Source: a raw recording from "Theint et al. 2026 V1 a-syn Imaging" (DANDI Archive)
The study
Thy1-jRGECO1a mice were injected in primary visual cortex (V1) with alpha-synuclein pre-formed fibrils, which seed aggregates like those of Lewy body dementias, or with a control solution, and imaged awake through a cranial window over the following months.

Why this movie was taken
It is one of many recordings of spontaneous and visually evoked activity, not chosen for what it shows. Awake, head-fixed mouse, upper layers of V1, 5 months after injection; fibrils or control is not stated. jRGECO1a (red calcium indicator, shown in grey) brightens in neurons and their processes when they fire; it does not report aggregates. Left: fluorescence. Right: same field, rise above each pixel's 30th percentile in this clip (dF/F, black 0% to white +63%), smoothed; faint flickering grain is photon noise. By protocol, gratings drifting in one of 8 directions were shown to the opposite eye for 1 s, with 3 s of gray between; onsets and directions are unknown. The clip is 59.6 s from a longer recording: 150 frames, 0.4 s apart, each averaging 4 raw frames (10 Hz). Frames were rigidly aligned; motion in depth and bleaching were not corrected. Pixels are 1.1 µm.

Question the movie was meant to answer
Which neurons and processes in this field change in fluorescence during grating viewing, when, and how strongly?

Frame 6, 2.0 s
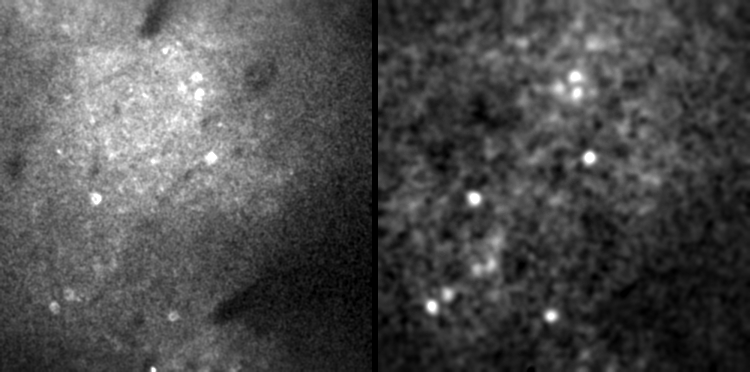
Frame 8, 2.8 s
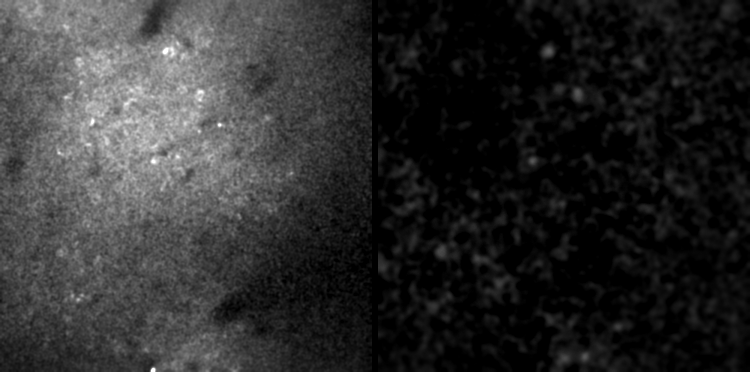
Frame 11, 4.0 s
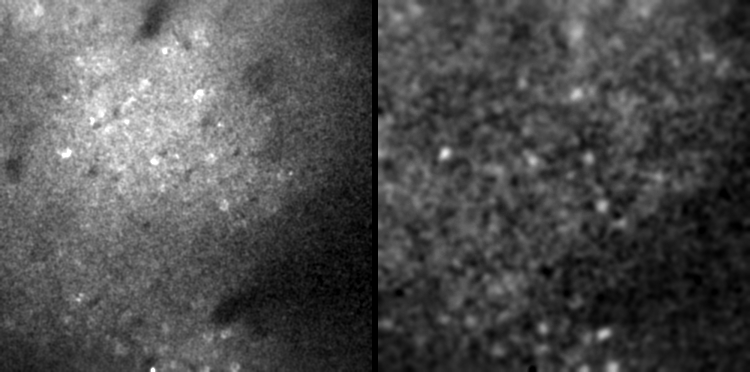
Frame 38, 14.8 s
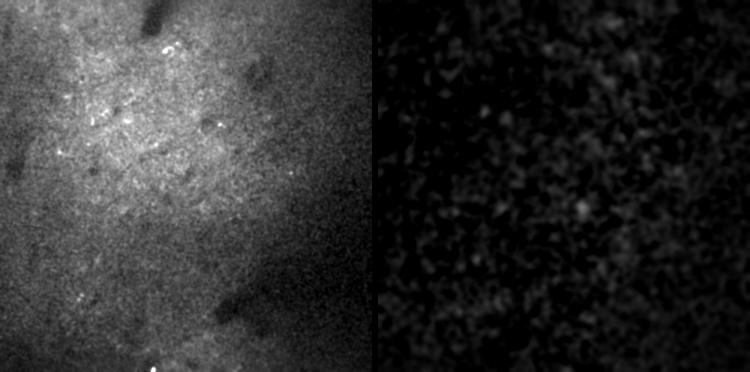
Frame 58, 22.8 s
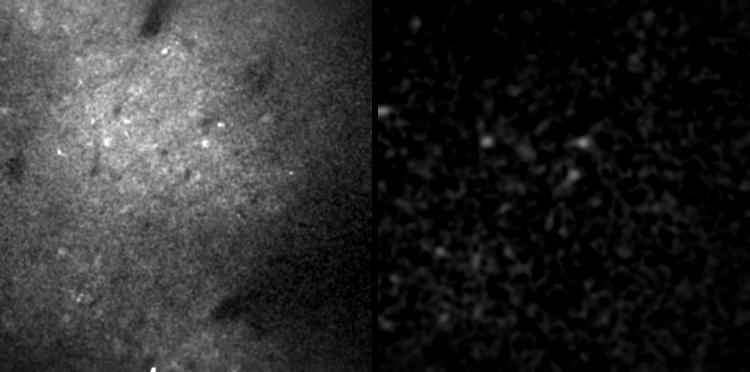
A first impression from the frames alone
The off-grid burst at 2.0 s returns in part at 33.6 to 34.0 s, so it may be a late stimulus response rather than only a focus change. The summary set the 2.0 s rise apart as off the 4 s grid and mixed with focus motion. Three bodies bright at 2.0 s reappear at matching positions about 32 s later. The right-hand body is raised at 33.6 s, the lower-left one at 34.0 s, and the trio soma at both. A second neuropil hump (33.2 s) precedes them. Inference: some neurons respond about 2 s after a particular grating peak, as an OFF or delayed response, and the sequence repeats every eight gratings. The return is weaker and spread over two frames. Focus motion at 2.0 s remains real, and the trio soma was starting its own long bout.

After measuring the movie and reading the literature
One-off burst between gratings, little of it repeats
In mouse visual cortex eleven bodies lit up together between two grating responses; the responses to the gratings repeat every 32 seconds, but only two of those eleven bodies clearly brighten again in the frames named one round later, so one repeat cannot show that this was a delayed response to a grating.

What cannot be done comes first: the test that this idea needs, the same cells over every round with the stimulus log, cannot be run on a clip that holds one repeat of this event. Nor can depth or behaviour be measured directly. The nearest available test, a late repeat in three other grating movies, came out against it (0 of 3).

Mouse visual cortex was imaged during gratings 4 s apart. Brightness peaks near multiples of 4 s; the rise at 2.0 s is off that grid and as large as a grating response. Eleven of 122 active bodies brighten in that one frame, more than in any of the other 59 off-grid frames, and most fade as grating-evoked transients do.

The reader's premise of a fixed eight-grating cycle holds up. The cells active at each grating peak resemble those eight gratings later in 7 of 7 pairs (mean r 0.47; at most 0.14 at other lags up to 12), and so do those in three of five other movies, though not in the black-screen one. The method thus finds a repeat where there is one. That the order is fixed is inferred from the cells, not read from a log.

The burst itself mostly does not return. In the two frames named, 2 of 11 bodies brighten again, at about 40-50% of their first size; in a wider window, 3 of 11. The trio soma bright in both was starting its own bout and was bright before the burst. The trio's upper soma and the two strongest burst bodies are silent. Without the two returning bodies the pattern match is 0.08.

Against my reading, late events overlap one round later more than shuffling predicts (7 against 2.1, p 0.013). Without the pair of rounds that prompted the question this is 4 against 1.8, p 0.086. Late-phase patterns also correlate weakly (0.11-0.15), and a mean late hump exists. A few real late responders are therefore possible.

Could the processing have made it? Left-panel contrast, not the baseline-divided panel, was measured. Movement within an averaged frame or in depth is not excluded: static structure is blurred at frames 6-7, though bright features lose contrast at a grating peak too. Only 1 of 11 burst bodies has a repeating grating response, so their tuning is mostly unknown.

A one-off shared event is the likeliest reading (55%, inferred). Late, selective V1 activity after grating flashes is already published (PMC4537103). The source preprint could not be read. The full 150 s recording, with four repeats or more, would decide.

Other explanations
(1) Delayed or OFF response of a few cells to one direction, about 20%. For: fixed 8-grating order is inferred from 7 of 7 grating-peak pairs with r 0.31-0.59, so 2.0 and 34.0 s fall at the same place in the sequence; 2 of 11 bodies return; the p 0.013 excess. Against: one testable repeat pair, about half amplitude, 8 of 11 absent, right body early by 0.4-0.8 s, 0 of 3 other movies show a late repeat.
(2) Movement, in depth or within a frame's 4-frame average, makes or mixes cells, about 15%. For: frames 6-7 have the 2nd and 3rd lowest match to static structure of 150 (0.570, 0.573; median 0.610), and static bright and dark features both lose contrast (z -3.9 and +2.5). Against: bright-feature contrast falls with neuropil brightness in general (r -0.67) and equally at a grating peak (frame 131, z -3.9), while dark features do not change there (z 1.0); the leading components of static structure show no jump at frame 6; most of the burst bodies decay as on-grid transients do. Axial motion was not isolated. 
(3) Photon noise or display scaling, under 2%: z up to 17.5, and rings are visible in the left panel.
(4) The trio soma merely begins its own bout: very likely for that one cell.

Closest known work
Nearest: PMC4537103 (Funayama 2015), opened by keyword passages. In awake mouse V1 layer 2/3 a brief grating flash evokes an early and a stimulus-selective late (0.4-2 s) response. Same: late activity after a grating. Differs: 17-50 ms flashes, many trials, known orientations; here 1 s drifting gratings, one pair, unknown onsets. 
PMC8376248 (Perez-Ortega 2021), opened by keyword passages: co-active ensembles in spontaneous and grating-evoked activity of mouse V1. Same: groups of cells active together; differs: tracking over weeks, no late phase-locked test. 
PMC8643497, opened by keyword passages: raised activity, and raised correlation during whisking, in somatosensory cortex after striatal fibrils; differs in area and route, and this mouse's group is unknown. 
PMC5030095, seen only as a search opening: behavioural state modulates mouse V1. 
Left as new: nothing established; only the unproven suggestion of a state-gated late response after 1 s gratings.

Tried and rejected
Small movement as the shown cause: weakened, because loss of bright-feature contrast also occurs at a grating peak. Burst mixing cells of different tuning as strong evidence: withdrawn, since only 1 of 11 has a repeating grating response. Low-pass maps: frame 6 resembles frame 84 (r 0.43) but more so frame 11 (0.51), so not specific. Rise in vessel areas at frame 6 (+15 to 25%) is like grating peaks, so does not tell focus change from neuropil light. A first motion script failed on a library argument and was rerun. Overlap windows and late-phase p values are uncorrected, and the window was chosen after it was seen. Excerpting leaves one repeat pair for this event; averaging 4 raw frames blurs timing below 0.4 s; the right panel's 30th-percentile baseline and smoothing were avoided by measuring local contrast in the left panel.

